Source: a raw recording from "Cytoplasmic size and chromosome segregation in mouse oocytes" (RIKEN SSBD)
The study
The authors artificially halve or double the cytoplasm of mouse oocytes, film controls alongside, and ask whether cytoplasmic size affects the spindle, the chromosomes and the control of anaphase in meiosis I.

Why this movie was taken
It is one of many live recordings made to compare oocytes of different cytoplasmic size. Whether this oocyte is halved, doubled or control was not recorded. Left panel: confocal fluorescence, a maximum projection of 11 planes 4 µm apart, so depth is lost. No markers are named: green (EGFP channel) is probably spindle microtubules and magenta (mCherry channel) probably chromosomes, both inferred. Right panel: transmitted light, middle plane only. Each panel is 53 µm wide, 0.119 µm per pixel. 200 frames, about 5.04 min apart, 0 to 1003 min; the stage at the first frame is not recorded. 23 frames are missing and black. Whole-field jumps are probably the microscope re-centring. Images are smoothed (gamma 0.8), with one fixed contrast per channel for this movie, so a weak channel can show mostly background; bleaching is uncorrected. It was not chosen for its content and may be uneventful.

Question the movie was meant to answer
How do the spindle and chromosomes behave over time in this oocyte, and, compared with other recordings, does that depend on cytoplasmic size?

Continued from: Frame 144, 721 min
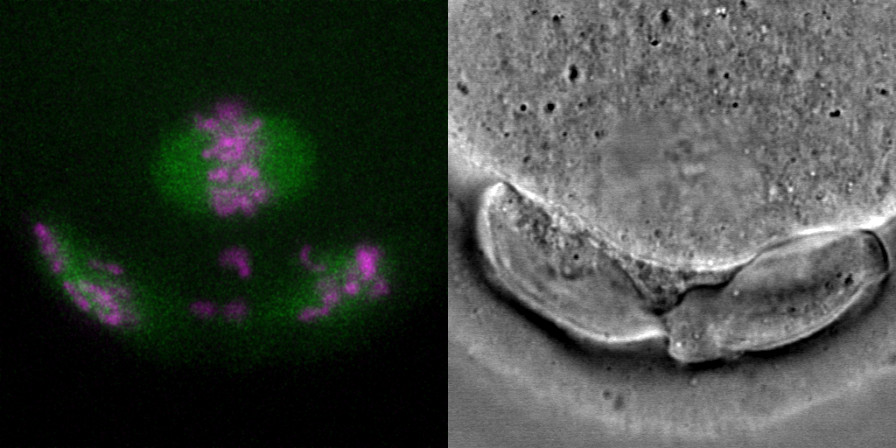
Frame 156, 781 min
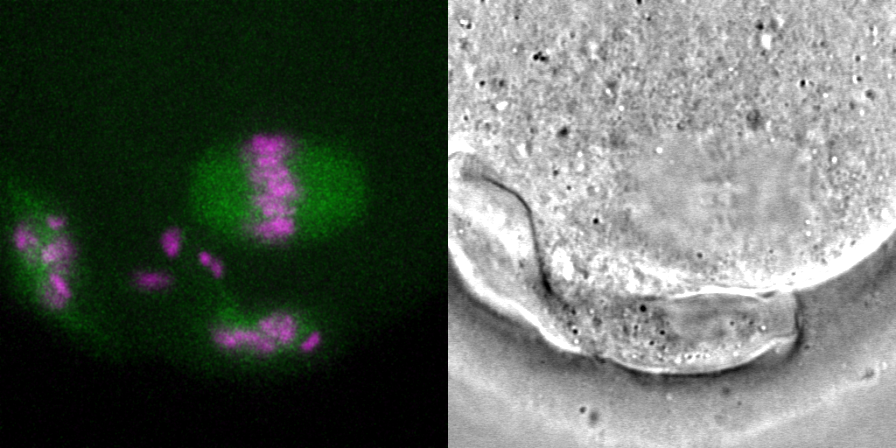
The oocyte maintains its metaphase II-like state and tightens chromosome alignment. Its plate looks ragged through 761 min, but by 781 min has narrowed from about 7–8 to 6 µm, while the spindle lengthens slightly to about 21 µm. Kinetochores are probably balancing their pulling forces better, though a more side-on view could contribute. Sisters have not separated, as expected under Emi2-dependent arrest.

The polar body has not visibly completed its split. Its outer notch is shallow by 731 min and nearly smooth now; its main chromosome clusters reach roughly 35 µm apart, then return to about 28 µm. The furrow may have relaxed, making my 721 min expectation of near completion doubtful, although rotation also changes the plane. The smoother lobe retains a sharp inner boundary, while the granular wedge now looks continuous with the other lobe, weakening the third-compartment idea.

Stragglers remain condensed around the wedge, joining neither main cluster; some overlap the oocyte boundary, so their ownership stays unresolved.

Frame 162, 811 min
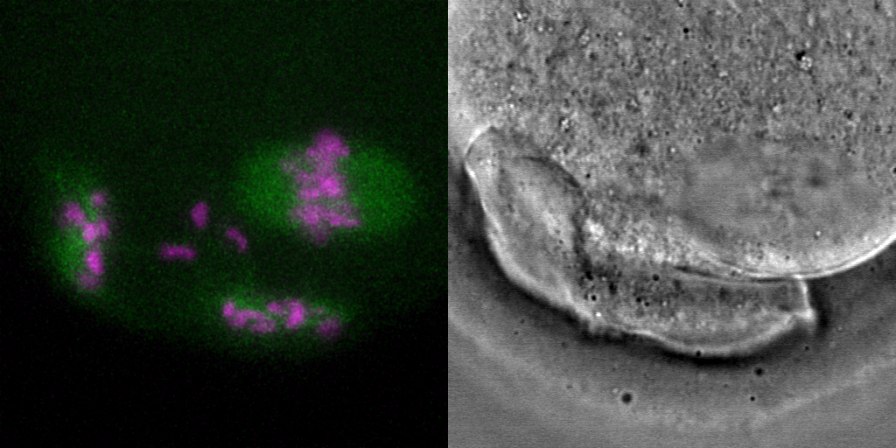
The oocyte keeps its bipolar metaphase II-like spindle, and its chromosomes look less neatly aligned at the end than at 781 min. The plate stays compact, about 5.5 µm thick, through 801 min with slight fraying at one edge, becomes oblique at 806 min, and at 811 min spreads about 8 µm along the spindle. The spindle keeps its projected length of roughly 21 µm throughout, so simple tipping toward the viewer would not account for this spread. Unequal kinetochore pulling may be shifting individual chromosomes, as attachments are continually adjusted while anaphase is withheld. The wide band rests on this last frame alone, so it could be a brief oscillation rather than lasting loss of alignment. The partition lies about 2 µm closer to the spindle after 801 min, when the focal plane also changes. The chromosomes do not form two separating groups, so anaphase II is not evident.

The polar body makes no visible progress in splitting. Its main clusters remain about 25–27 µm apart, and the three stragglers stay condensed between them, with no nucleus re-forming. The lobes' inner boundary blurs, more likely through focus than membrane loss.

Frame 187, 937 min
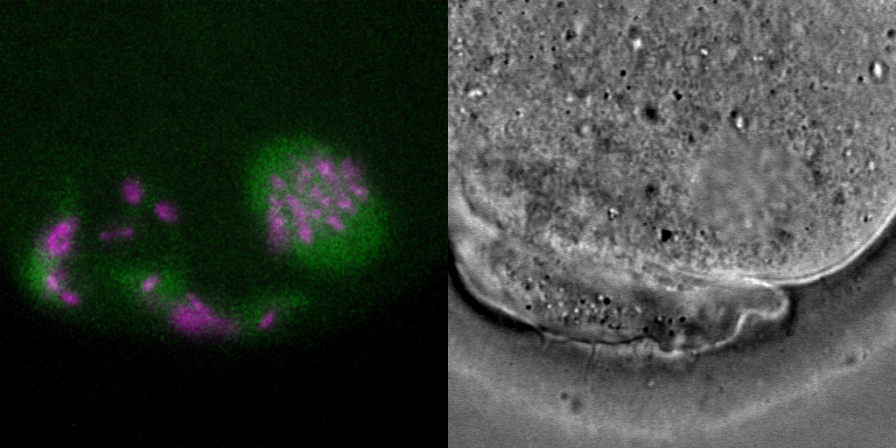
The oocyte keeps its metaphase II-like state, but its spindle turns partly end-on to the viewer. The plate is again fairly compact at 816–832 min, so the widening at 811 min was brief. By 852 min the spindle axis lies oblique, and by 937 min the outline has become shorter and rounder, about 18 by 13 µm. Its chromosomes spread into roughly 20 bodies over about 12 µm, consistent with 20 aligned sister pairs. Tilt probably explains most of this broadening, but the band also measured about 8 µm at 887–902 min, when the spindle looked nearly full length, so some real loosening is possible. No separating groups appear, so anaphase remains withheld.

The polar body's attempted split has probably failed. Its main clusters draw from about 25 to 17 µm apart, mostly by 887 min, while the boundary between the lobes fades and vesicles collect around it. Furrow regression would explain this, but rotation could contribute: stragglers change in relative brightness, suggesting movement in depth. The second cluster sheds a body at each end, still among microtubules. By 917 min fine strands extend from the polar-body surface, possibly retraction fibres as it wrinkles.

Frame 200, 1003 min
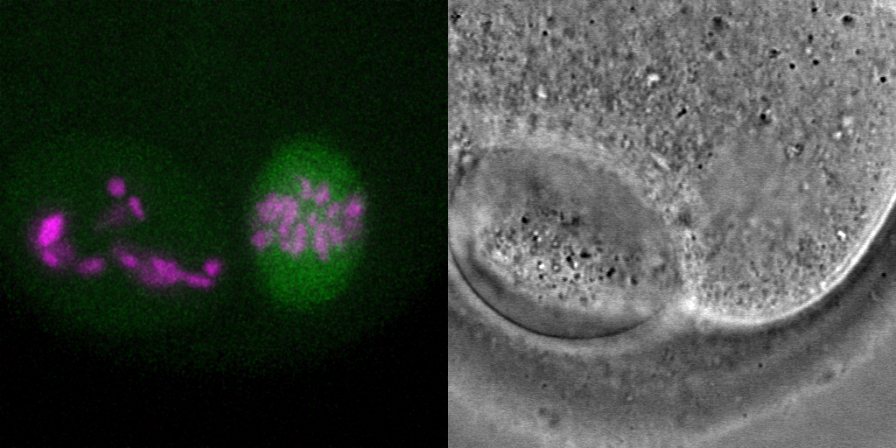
The polar body retracts its folds and rounds into one smooth compartment, while the oocyte keeps its metaphase II-like spindle. A flattened cell about 11 µm thick becomes an ellipsoid roughly 30 by 20 µm, mostly between 958 and 983 min, and presses into the oocyte. Its clustered microtubule signal fades from about 953 min and is nearly level with cytoplasm by 1003 min, while the oocyte's spindle stays as bright, so this is depolymerisation rather than bleaching. Its chromatin clumps into smoother masses without a visible nucleus. Lost cortical contractility as well, perhaps in early degeneration, could explain the rounding; swelling is possible, but rounding of a flat cell could suffice.

With no internal boundary visible, the attempted split has almost certainly failed. The disputed stragglers now lie within the polar body's outline, favouring its ownership and weakening the third-compartment idea.

The oocyte's spindle turns partly back toward side view, about 19 µm long, with its chromosomes in an 8 µm-thick equatorial band. It is still shorter than the 21 µm seen earlier, so some tilt probably remains, and there is no anaphase II. Any effect of cytoplasmic size needs comparison with other recordings.

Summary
The oocyte divides its chromosomes twice without centrosomes, building each spindle from microtubules organised around chromatin and MTOCs, and normally giving up little cytoplasm. Here its nucleus moved toward the cortex and broke down between 40 and 45 min. The oocyte condensed its bivalents and gathered them around a microtubule ball by about 186 min. The ball became bipolar by about 252 min, and the bivalents formed a band by 282 min and a plate by 312 min. Anaphase was withheld until about 559 min, probably by checkpoint restraint of APC/C. Two chromosome sets were clear by 570 min, and the cortex raised a two-lobed protrusion beside them. The spindle then rotated, so that the set first overlapping the bulge stayed in the oocyte and the other entered a large polar body. The central spindle narrowed to a midbody-like waist by 645 min and came apart by about 660 min; abscission was never proven. With no interphase, the oocyte built a second spindle, aligned by 706 min, and kept it to 1003 min without anaphase II, as expected of an unfertilised egg. Meanwhile the polar body attempted a disordered split, failed, and rounded up by 983 min as its microtubules faded.

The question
This movie answers the descriptive part fairly clearly and the size part not at all. The spindle passed from ball to bipolar (about 242–252 min), held its bivalents for hours, separated homologues around 559–570 min, and re-formed as a stable metaphase II-like spindle (706–1003 min). Anaphase began roughly 8.5 h after nuclear breakdown. Projection limits the reading: tilted plates mimicked lost alignment around 430–480 min and largely at 937 min, and individual attachments, checkpoint activity and chromosome-count errors cannot be judged. Arcs of cortex suggest a diameter of 65–73 µm. An oocyte of about 54 µm in another recording of the set (L20) has roughly half that volume, so this one does not look halved, but treatment is unrecorded. No anaphase was seen in the frames sampled from three other recordings, whose treatment is also unknown, so any size effect needs matched oocytes.

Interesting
The polar body tried to divide (706–721 min), with opposing furrows and chromatin clusters up to about 35 µm apart, then apparently failed. It may have inherited Cdk1 and RhoA activity without an ordered spindle or Emi2-like arrest. I am fairly sure of the attempt, less of its cause. Imaging labelled kinetochores, membrane and active RhoA would test it.

The polar body was unusually large, about 36–38 µm wide though flattened. Distance from the cortex is an unlikely cause, as the spindle's flank lay only 2–3 µm away. More likely the spindle entered anaphase roughly parallel to that cortex, so both sets raised it before rotation settled which left. Enlarged polar bodies also occur in about 14% of control-injected oocytes elsewhere (PMC6168559). The width and rotation are clear; the volume and cause are not. Three-dimensional membrane imaging, relating spindle angle at anaphase to polar-body volume, would test this.

The second spindle became bipolar far faster than the first: an elongated outline appeared by about 665–670 min, minutes after the midzone collapsed, against about 3 h from first microtubules to elongation in meiosis I. Alignment itself took similar times, roughly 30–40 min from bipolar spindle to band or plate. Elsewhere, spindle formation takes 4–6 h in meiosis I and under 1 h in meiosis II, helped by upregulated factors such as Prc1 (PMC7253481). The timing is fairly firm, the cause here a guess. Imaging Prc1, or depolymerising microtubules briefly after anaphase, would test it.

